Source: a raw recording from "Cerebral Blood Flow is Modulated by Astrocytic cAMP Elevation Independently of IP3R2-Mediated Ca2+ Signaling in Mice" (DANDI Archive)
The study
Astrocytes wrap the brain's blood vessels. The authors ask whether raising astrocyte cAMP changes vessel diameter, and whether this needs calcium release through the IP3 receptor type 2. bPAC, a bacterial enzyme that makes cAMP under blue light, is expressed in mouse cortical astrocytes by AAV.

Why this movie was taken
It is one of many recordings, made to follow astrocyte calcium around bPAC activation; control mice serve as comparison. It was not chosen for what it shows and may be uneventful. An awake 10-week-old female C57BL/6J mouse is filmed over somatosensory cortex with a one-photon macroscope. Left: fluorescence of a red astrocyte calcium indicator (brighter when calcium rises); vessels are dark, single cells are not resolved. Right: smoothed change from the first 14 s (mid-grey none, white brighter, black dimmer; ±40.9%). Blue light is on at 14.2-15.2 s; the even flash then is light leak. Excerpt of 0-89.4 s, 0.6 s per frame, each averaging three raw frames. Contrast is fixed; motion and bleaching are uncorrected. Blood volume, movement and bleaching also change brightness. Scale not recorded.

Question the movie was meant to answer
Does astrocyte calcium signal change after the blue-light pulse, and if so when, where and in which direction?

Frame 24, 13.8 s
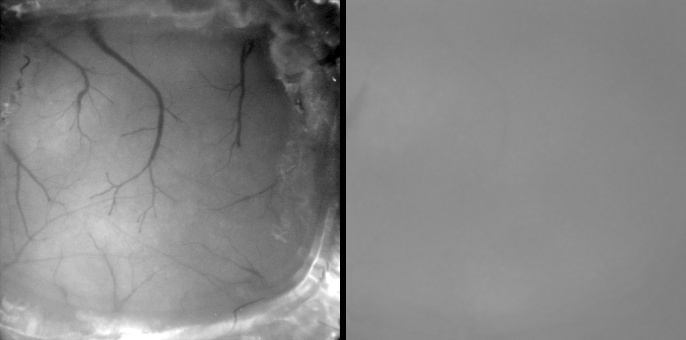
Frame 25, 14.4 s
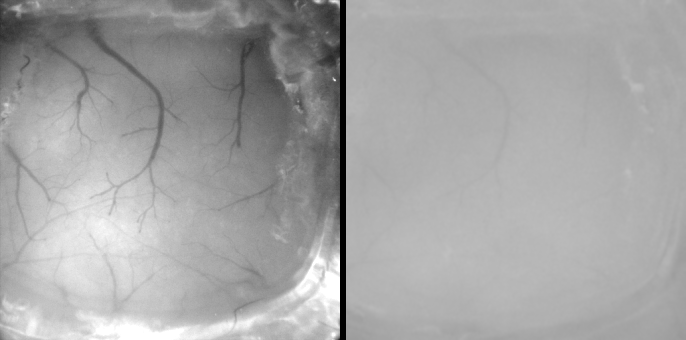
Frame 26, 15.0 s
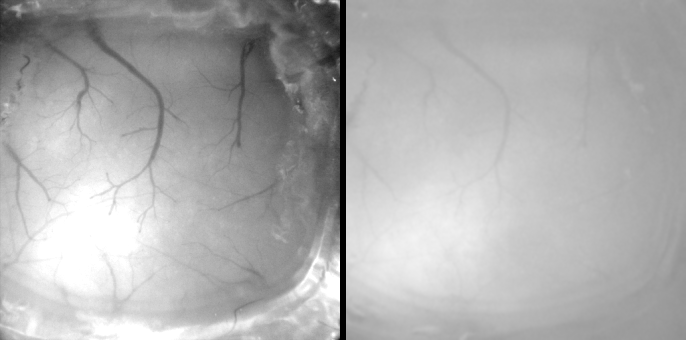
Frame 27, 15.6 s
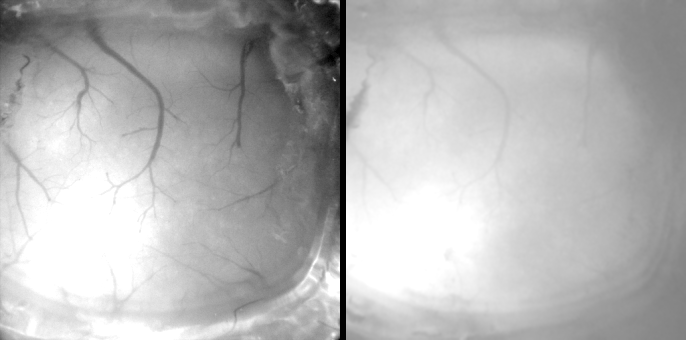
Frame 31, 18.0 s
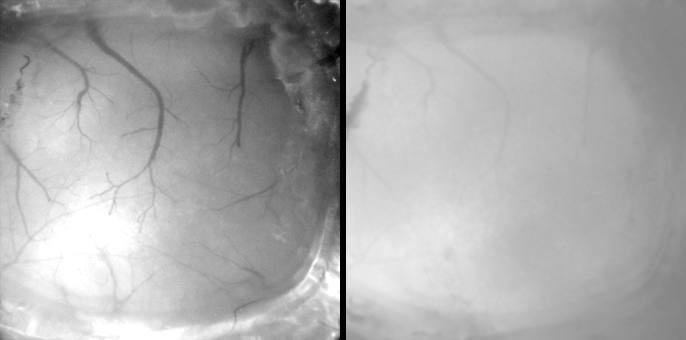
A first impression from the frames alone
Astrocyte calcium signal appears to rise within about a second of bPAC activation, with no visible wave. Seen: at 14.4 s the jump is nearly even over cortex and rim, as leak should be. At 15.0 s the rim weakens while the far-branch region climbs to about a third above baseline. At 15.6 s the rim is near baseline and the patch passes the 40.9% ceiling, and the peak follows near 16.2 s. Inference: cAMP must be made and coupled to calcium release in roughly a second. That is faster than expected if cAMP has to accumulate slowly, and it suggests tight cAMP-to-store coupling, a pre-primed store or a light effect on the indicator. The notes report that a control mouse showed only leak, but that is one animal.

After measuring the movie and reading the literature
Light-made cAMP raises astrocyte calcium within about a second
In 5 of 5 recordings from three mice whose astrocytes carry a light-driven cAMP enzyme, a one-second blue flash was followed by a brighter calcium-indicator signal within about 1.4 seconds, while the single control recording (1 of 1) showed only stray light.

What could not be tested comes first. Only one control mouse was on offer, and no knockouts, cAMP readout or unaveraged frames. So a brightness rise after light is seen; that it is calcium, driven by cAMP, is inferred, and how cAMP would release calcium is untested.

The observation stands in 5 of 5 bPAC recordings from three mice, and in 0 of 1 control. During the flash the camera sees stray light, nearly even over cortex and rim in the main movie; then the rim falls back while cortex brightens. Removing 0.65 of the first flash frame from the second, the share seen in the control, leaves a patch rise of 13-41% by 1.2-1.4 s after light-on. Even if that second frame were fully lit, the patch rise exceeds every other step in the same recording, 5 of 5, though narrowly in 131. Outer cortex fails this harsher test in several movies, so there the rise is certain only from the next, leak-free frame, where it is at least 12.9% everywhere and about zero in the control.

Processing did not create it: both panels agree wherever unclipped, and smoothing does not blend frames. Three-frame averaging does limit timing to about 0.6 s, and the display ceiling hides the patch peak.

The control argues against startle and photoswitching of the red indicator, a known hazard. So does continued brightening after light-off, seen in the unsaturated right region of 5 of 5 movies, but nearly absent in 056 (+1.0%, and 0.0 in its mid region).

Two parts of the first reading need changing. The early patch lies at nearly the same image position in three mice with different vessel trees, so light delivery or expression probably sets it, not the trunk's far branches. No wave is seen in three movies tested, the centre leading slightly in two; in 131 the right region peaks two frames late. And the speed is not surprising: bPAC-driven cAMP-gated currents in neurons peak within 1.2 s, so primed stores are not required, though dark activity could prime them.

The nearest work opened is a light-driven Gs receptor that raises calcium in cultured astrocytes through adenylate cyclase, PLC and released ATP. What is left as new is the time scale in awake cortex, against 2.8-5.7 s for Gq light activation under anaesthesia, a loose comparison. The source paper could not be opened, and its title and design make it likely that the rise is shown there. The finding is real, probably biological, largely expected and of modest interest.

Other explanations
1. Calcium-independent photoswitching of an mApple-type red indicator (about 10%). For: blue light gives a transient false red rise in jRGECO1a and R-CaMP2; in 056 the mid region is flat from frame 27 to 28. Against: none in the control (0 of 1) at similar leak; brightness still grows from frame 27 to 28 in the unsaturated right region of 5/5 (+3.1, +3.0, +6.6, +6.1, +1.0%). Missing test: more indicator-only mice.
2. Startle or visual response to the flash (about 4%). Against: the awake control gave none; but one control animal on one trial could simply not have reacted.
3. Chance spontaneous event (<1%). One precedes the pulse in 129; 131 and 046 had quiet baselines and 5/5 respond.
4. Residual leak, blood volume or movement (about 3%). Frame 27 is leak-free in the control; the rim of bPAC movies still holds 209-583 raw units then, read as scattered cortical signal but not proven. Dilation should dim, not brighten. Shifts are <=0.1 px through frame 32.
5. Spreading wave from the far vessel branches (about 5%). For: centre leads slightly in 129 and 128, right region later in 131. Against: common peak frame in 129, 128, 046; patch position unrelated to vessels. A front crossing within 0.6 s is not excluded.
6. Tag fluorescence could explain frame-25 excess, not frame 27 onward.

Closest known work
NEAREST: PMC4169180 (opened): light-driven Gs receptor (opto-beta2AR) in cultured astrocytes raises calcium, blocked by adenylate cyclase and PLC inhibitors and largely ATP-dependent. Same: light-driven cAMP pathway gives astrocyte calcium. Differs: receptor not enzyme, culture not awake cortex. Left as new relative to the papers opened: the roughly one-second time scale in awake cortex; the source paper may already have it.
PMC8522238 (opened): wild-type bPAC cAMP-gated currents peak within 1.2 s, decay half-time 10 s. Same enzyme; neurons, no calcium.
PMC8019746 (opened): opto-alpha1AR (Gq) astrocytes in vivo, 1 s blue light, onset 2.76 s (strong) or 5.71 s (weak). Different pathway, urethane, two-photon, onset at 120% F/F0, so only a loose comparison. Strong light also drove receptor-negative cells, a caution for light effects here.
PMC6981284 (opened): after foot shock, calcium peaks at about 7 s and cAMP at about 42 s; natural signals.
PMC12554215 (opened): red-light PAC in cortical astrocytes; LTP not requiring IP3R2; no calcium latency in passages read.
PMC13355343 (passages): mainly calcium driving cAMP; cites calcium transients through alpha1/alpha2 but not beta receptors, which counts against a general cAMP-to-calcium link.
PMC10487464 (passages): Gq calcium and blood flow.
PMC4846379, PMC13167472 (opened): red-indicator photoswitching.

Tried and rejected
Spreading wave from the vessel branches: not seen at 0.6 s resolution in 3 of 3 movies tested; 131 right region peaks two frames late. Leak as the whole signal: rejected by control and frame 27.

Processing as the cause: left-panel brightness, converted back to raw units, gives the same course as the smoothed right panel wherever neither is clipped (129 mid 12.3, 19.4, 23.4, 25.7 against 12.3, 19.5, 23.5, 25.8), so smoothing and baseline division did not make it. The control returns to zero by frame 27, so frames are not blended over time. Three-frame averaging does mix lit and unlit raw frames in frame 26 and cannot fix onset better than about 0.6 s. The fixed display ceiling hides the patch peak. The excerpt start only sets the baseline, which contained a spontaneous event in 129 and in the control.

Frame 25 for timing onset: rejected, leak not proven uniform (patterned in 131, 128, 056). Rim as pure leak monitor in bPAC mice: imperfect, frame 26/25 ratio 0.71-0.88 against 0.64 in control. Comparing response size across recordings of mouse Ca8: not interpreted, baseline brightness also fell.

